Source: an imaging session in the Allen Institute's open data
# A thin band of fast cells in a visual cortex that fast motion largely quiets

When stripes raced across the screen in front of this mouse, most neurons in its primary visual cortex became less active than they were on a blank grey screen. One depth stood out. At 218 µm below the surface, 42% of neurons were excited by the fastest stripes, as many as were suppressed. Just 42 µm deeper, 9% were excited and 84% were suppressed. Mouse visual cortex is known for mixing cells of different preferences side by side, but in this column sensitivity to speed was sharply layered.

The mouse was unusual too. It ran for 93% of the hour, at a median of 73 cm/s, and covered about 2.4 km. What follows describes one patch of cortex, on one day, in one animal that was almost always running.

## The circuit and the experiment

Primary visual cortex (V1) receives the retina's signals through the thalamus. Thalamic axons end most densely in layer 4, which excites layers 2 and 3 above it and layer 5 below. The same axons excite inhibitory interneurons, so every stimulus delivers both drive and restraint. Whether a cell speeds up or falls quiet depends on the balance.

The mouse, a seven-month-old female, expressed the calcium indicator jGCaMP8s in excitatory and inhibitory neurons alike, concentrated in their cell bodies. A two-photon microscope recorded 4,015 neurons in eight stacked planes, each 400 µm square, from 54 to 340 µm deep. Activity is given as the percentage change in a cell's fluorescence (ΔF/F). Cell bodies were smallest and most numerous at 218 and 260 µm and larger again at 340 µm. This suggests that those two middle planes lie in or at the top of layer 4 and that the deepest reaches layer 5. The depths are shallow for those layers, however, and no anatomical marker confirms the assignment.

The mouse had no task. It watched gratings drift in eight directions, each for two seconds, with one second of grey between them and an occasional blank trial. One series varied contrast from 5% to 80% while one stripe cycle passed per second (1 Hz, or 25 degrees per second). The other held contrast at 80% and varied the drift rate from 1 to 15 Hz (up to 375 degrees per second). Stripe width never changed, so speed cannot be separated from flicker rate. Each series ran twice, with six minutes of grey screen at the midpoint. As expected of V1, 69% of cells were excited by at least one grating, most were sharply tuned to orientation, and 1 Hz was the most commonly preferred rate.

## Fast motion suppresses most of the column

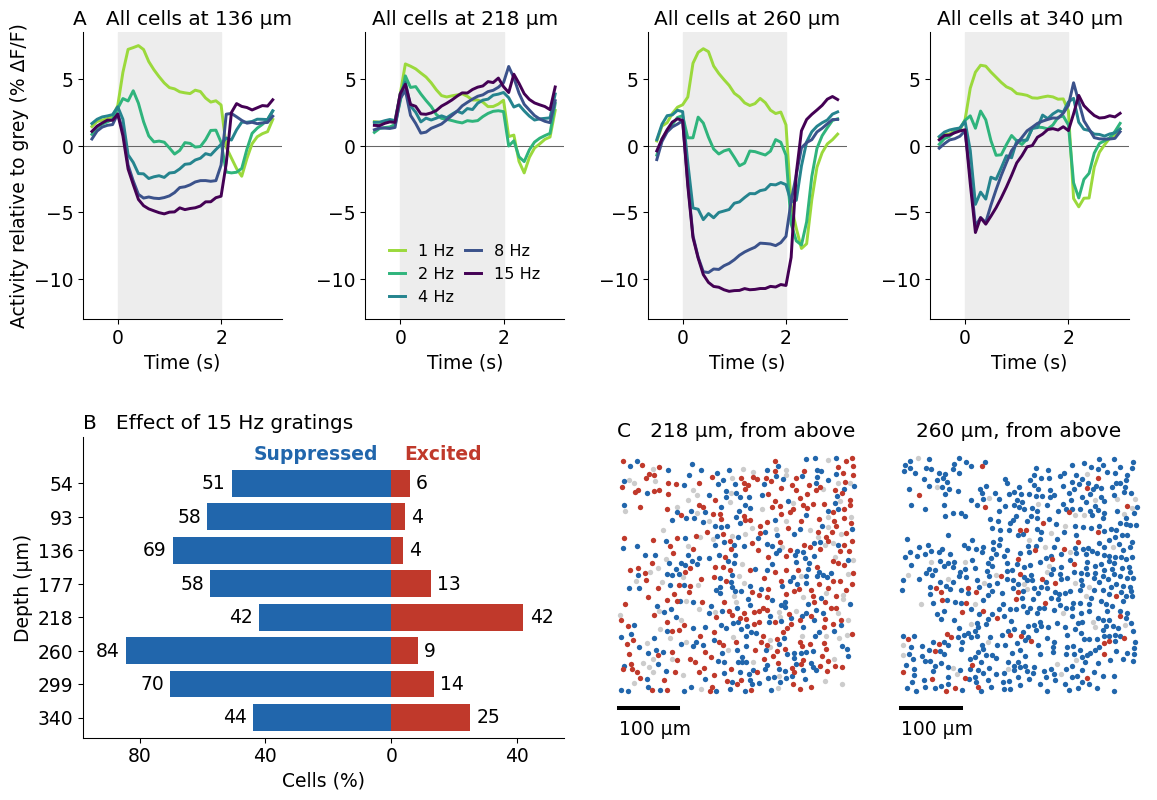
*Figure 1. (A) Average activity at four depths; shading marks the grating, and zero is the level during the long grey period. (B) Shares of cells suppressed and excited at 15 Hz; one effective direction is enough to count as excited. (C) The same classes in two adjacent planes; grey cells are in neither.*

Suppression spread steadily as the stripes sped up. The share of cells whose activity fell reliably below its pre-stimulus level was 14% at 1 Hz, 24% at 2 Hz, 37% at 4 Hz, 45% at 8 Hz and 61% at 15 Hz. Total firing, as estimated from the calcium signals, was about 1.5 times the grey-screen level at 1 Hz, little more than on blank trials in this series (1.4), and 0.6 times that level at 15 Hz. At 260 µm it fell to about a quarter. Average activity in that plane dropped on every one of the 113 presentations at 15 Hz, whatever the direction.

The suppressed cells were not blind: 62% of them were excited by some slower grating. Nor were they merely reporting a change in running. The drop at 260 µm was as large on the seven trials when the mouse was slow or still as when it ran. The exact share depends on how it is counted. It was 52% when measured against blank trials, and 48% after subtracting the whole glow of the surrounding tissue, which still left 74% suppressed at 260 µm. Most drops were modest, exceeding 10% ΔF/F in only a quarter of all cells.

A likely mechanism is feedforward inhibition. In rabbit V1, fast-spiking interneurons of layer 4 pool nearly all the thalamic axons that end near them, and they are more broadly tuned to direction and drift rate than their neighbours (Bereshpolova and colleagues, 2020). In mouse whisker cortex, such cells keep layer 4 quiet during sustained thalamic firing (Gutnisky and colleagues, 2017). A fast grating could hold this inhibition on while giving most cells too little excitation to overcome it. This session did not measure inhibition, and a withdrawal of thalamic drive could also lower activity.

## One band of cells escapes

Call a neuron a fast cell if at least one direction at 15 Hz reliably raised its activity by more than 10% ΔF/F. There were 607 of them. They made up 4% of cells at 93 and 136 µm, 13% at 177 µm, 42% at 218 µm and 9% at 260 µm. A second concentration, with weaker and later responses, appeared at 340 µm (25%). The main band shows clearly in only one plane, so it is probably less than about 80 µm thick.

The band extended across the whole field, with fast cells making up 37–48% of each quadrant, intermingled with suppressed cells. It was present in both halves of the session, among cells of matched brightness, and after background subtraction. On the seven slow or still trials it responded at three-quarters of its usual strength.

Many of these cells followed the individual stripes. Although the microscope visited each cell only 9.5 times a second, different trials caught different moments in the stripe cycle. In 37% of the band's fast cells, calcium rose and fell in step with the 15 Hz grating, against 2–3% at control frequencies or with the stripes turned at right angles. The scarcer fast cells in the two adjacent planes did the same about as often. Only 5% of those at 340 µm did.

The fast signal faded towards the surface. At 1 Hz, 150 cells from any depth were enough to identify the direction of motion on 94–100% of held-out trials, where chance is 12.5%. At 15 Hz the score was 100% at 218 µm but 46% at 93 µm and 56% at 136 µm. The band had no monopoly, though: the largely suppressed planes on either side still scored about 90% (177 µm) and 95% (260 µm).

Cells that lock to each stripe may be driven directly by the thalamus. In monkeys, the fast thalamic pathway ends in a tier of the input layer just above the slow one. It is tempting to guess that the band is a mouse counterpart, but one column in one animal cannot establish that. Weaker inhibition at this depth would give a similar picture. There was no sign that the band silences its neighbours. On repeats of the same fast grating, more activity in the band went with more in the suppressed cells below, not less (correlation 0.53), although shared fluctuations could hide an inhibitory link.

## At high speed the band keeps orientation and loses much of its direction preference

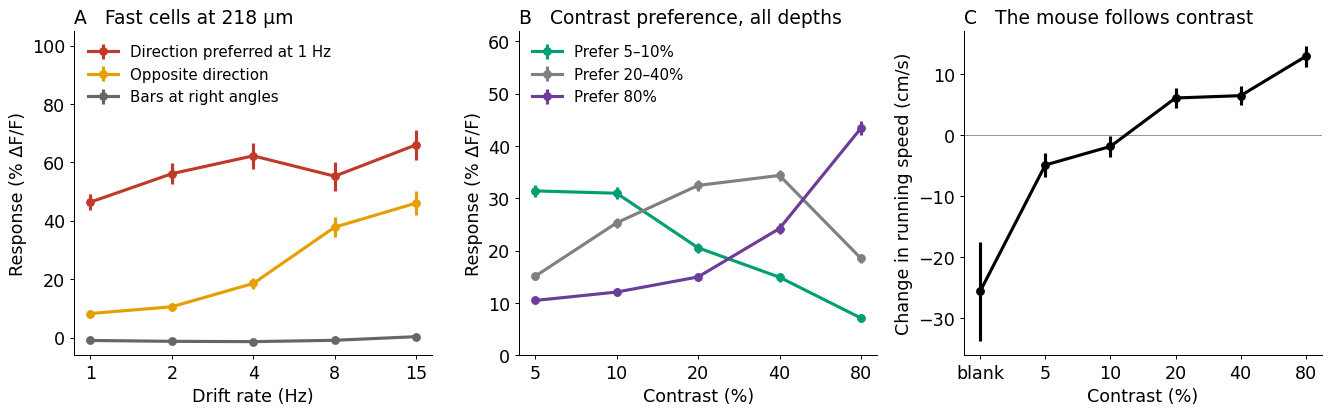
*Figure 2. (A) The 179 fast cells at 218 µm that also responded at 1 Hz. (B) Cells grouped by preferred contrast. In both panels, preferences come from half the trials and responses from the other half. (C) Change in running speed from the onset of a grating to its final second, in the contrast series. Bars are standard errors.*

The band's fast cells were mostly broad in their range of speeds, and 69% of them also responded at 1 Hz. At that rate these cells were strongly directional, giving 46% ΔF/F to their preferred direction and 8% to the opposite one. At 15 Hz the same two directions gave 66% and 46%. Stripes at right angles evoked essentially nothing at any rate.

Some cells changed sides. Of 157 with a clear direction preference at 1 Hz, 79 kept it at 15 Hz, 52 had no detectable preference along that axis, and 26 reliably preferred the opposite direction. Chance would produce about one such reversal.

This fits the standard account of the two kinds of tuning. Orientation preference comes from how a cell's inputs are laid out in space, which speed does not alter. Direction preference comes from a delay between inputs at neighbouring positions. A cycle at 15 Hz lasts only 67 ms, so a delay of tens of milliseconds can slip far enough around the cycle to cancel or invert the preference. The delays were not measured here, and the screen's jerky motion at 15 Hz, a quarter cycle per frame, may also contribute.

## Many cells prefer faint gratings

In the contrast series, a grating of only 5% contrast excited 20% of all cells, compared with 30% at 80% contrast. Because strong gratings also suppressed more cells, the average response was larger for the faint one: 2.8% ΔF/F against 1.2%. Activity rose by 1.4% even on blank trials, as the column recovered from the previous grating. Of the 2,255 cells excited in this series, 29% preferred 5% or 10% contrast. Their responses fell from 31% ΔF/F at the lowest contrast to 7% at the highest.

The weak average response to strong gratings depended on context. Shown among faster gratings in the other series, the identical 80%, 1 Hz grating gave 2.5% ΔF/F and excited over a third more cells. The column had probably adapted to the contrast series' unbroken run of slow gratings.

The cells that preferred low contrast were especially vulnerable to speed. Fast gratings suppressed 69% of them, against 39% of the cells that preferred 80% contrast. One source of inhibition, growing with both contrast and drift rate, could account for both effects.

Millman and colleagues (2020) found that weak gratings, especially during running, recruit VIP interneurons, which release excitatory cells from inhibition, whereas strong gratings recruit inhibitory somatostatin cells. A mouse that hardly stops running should show this regime clearly. One detail differs. They found low-contrast preference declining with depth and nearly gone in layer 5, whereas here it was as common at 218–340 µm (29%) as at 93–177 µm (30%).

The mouse's running also followed contrast. Between a grating's onset and its final second, it slowed by 5 cm/s for the faintest and accelerated by 13 cm/s for the strongest, partly recovering from a brief dip at onset. It slowed by 26 cm/s on the 14 blank trials of this series, but by only 5 cm/s on the 14 in the other. Running does not explain the neurons' preference for faint gratings, which was unchanged on trials of continuous fast running.

## The start and end of a grating expose the suppression

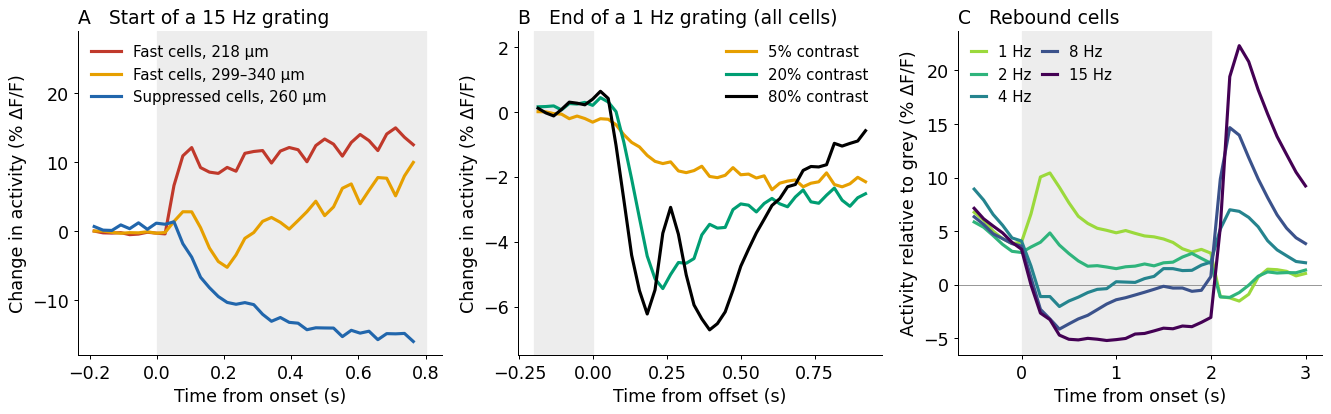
*Figure 3. (A) Responses at the start of a 15 Hz grating, averaged over directions; the fine ripple reflects sampling. (B) Population activity after a slow grating ends, relative to just before. (C) Rebound cells chosen in the first half of the session and shown in the second.*

The band responded about 50 ms after a fast grating appeared, and cells at 260 µm were declining by 100 ms. The deep fast cells behaved differently from both. After a small initial rise they were suppressed, reaching a trough at 0.2 s, and then climbed slowly. Averaged over directions, their response grew from 4% ΔF/F at about half a second to 18% near the end of the grating. In the final second, 37% of cells at 340 µm were excited, nearly as many as in the band. Their late start and poor stripe-following suggest that they are recruited indirectly, or only once the initial inhibition weakens.

The end of a slow, strong grating produced a suppression of its own. Population activity plunged below the grey-screen level, with a first trough at 0.19 s, a partial recovery at 0.25 s and a second trough near 0.38 s. The double dip recurred in all four blocks of trials and was absent at 5% contrast. The cells that dipped most were also those that 15 Hz gratings suppressed most (correlation 0.65), but mainly because active cells have more to lose: allowing for baseline activity left a correlation of 0.26. Whether the same inhibition acts in both cases is therefore open. The spacing of the troughs resembles the 5 Hz rhythm that familiar stimuli evoke in mouse V1 (Gao and colleagues, 2021), but two troughs are too few to identify an oscillation.

The end of a fast grating had the reverse effect. Nine percent of cells (348) burst above baseline when a 15 Hz grating vanished, compared with 0.4% after a 1 Hz grating. Of these rebound cells, 78% had been suppressed during the stimulus. The rebound appeared at 4 Hz and grew with drift rate. Release from inhibition is the simplest explanation. A related result is known: V1 cells that respond when visual flow halts can be accounted for by a preference for slow motion (Muzzu and Saleem, 2021). The grating here was never linked to the animal's running, so these bursts need not signal a violated prediction about its own movement.

## On a grey screen the column is active but loosely organised

Suppression is visible only in cells that have activity to lose. While the mouse ran in front of the grey screen, the median cell at 260 µm sat 11% ΔF/F above the level to which fast gratings drove it, and the median cell at 299 µm sat 8% above. At the other depths the margin was 1–3%. The lower part of the presumed input layer therefore seems to fire steadily without any pattern to look at, perhaps sustained by ongoing thalamic input. Part of its deep suppression may simply reflect that high starting point.

This ongoing activity bore only a faint imprint of visual tuning. Pairs of cells with very similar grating responses had a correlation of 0.04 on the grey screen, against 0.007 for pairs with unrelated tuning. The 20 main patterns evoked by gratings accounted for about 2.5% of grey-screen variance, three times the chance level but still very little. The band's fast cells were hardly more correlated with one another (0.01) than the average pair. That argues mildly for a band defined by shared visual input, and against a tightly coupled group that ignites on its own. Measurement noise lowers all these figures.

Running did not raise every cell's activity. On the grey screen 8% of cells increased with running speed and 16% decreased. Among the band's fast cells, 32% decreased and only 6% increased. The mouse was still for only about 24 seconds of this period, so these shares are rough.

## Preferences hold through the hour

The two runs of each series began 34 minutes apart. Among responsive cells in the drift-rate series, 80% kept exactly the same best direction, close to the 83% agreement between interleaved sets of trials, which reflects noise alone. The median cell's early and late tuning correlated at 0.91, and its best response retained 94% of its size. The pattern of excitation and suppression across cells at 15 Hz was equally steady (correlation 0.93).

Tuning in the contrast series moved a little more, with a correlation of 0.79 between runs against 0.85 for interleaved trials. The mouse ran somewhat more slowly in the second run, and responses to weak stimuli may depend more on its state. The focal planes shifted by less than 3 µm. On this timescale, preferences probably reflect stable connections.

## Few cells ignore the screen

None of the gratings clearly excited 1,246 cells, or 31% of the total. Their share was highest in the sparse top plane (68%) and lowest in the band's plane (16%). A survey that looked only for increases would call them unresponsive, yet fast gratings suppressed 74% of them.

Only 8% of all cells were neither excited by a grating, suppressed at 15 Hz, nor active on the rebound. Even most of these varied slightly with the stimulus, although at that level light from neighbouring cells is hard to exclude. The unexcited cells may be waiting for features that were never shown.

The clearest open question is whether the band at 218 µm belongs to mouse V1 in general, to this part of the visual field, or to this hard-running animal. Finely spaced recordings through layer 4 in other animals, both running and at rest, would decide it.

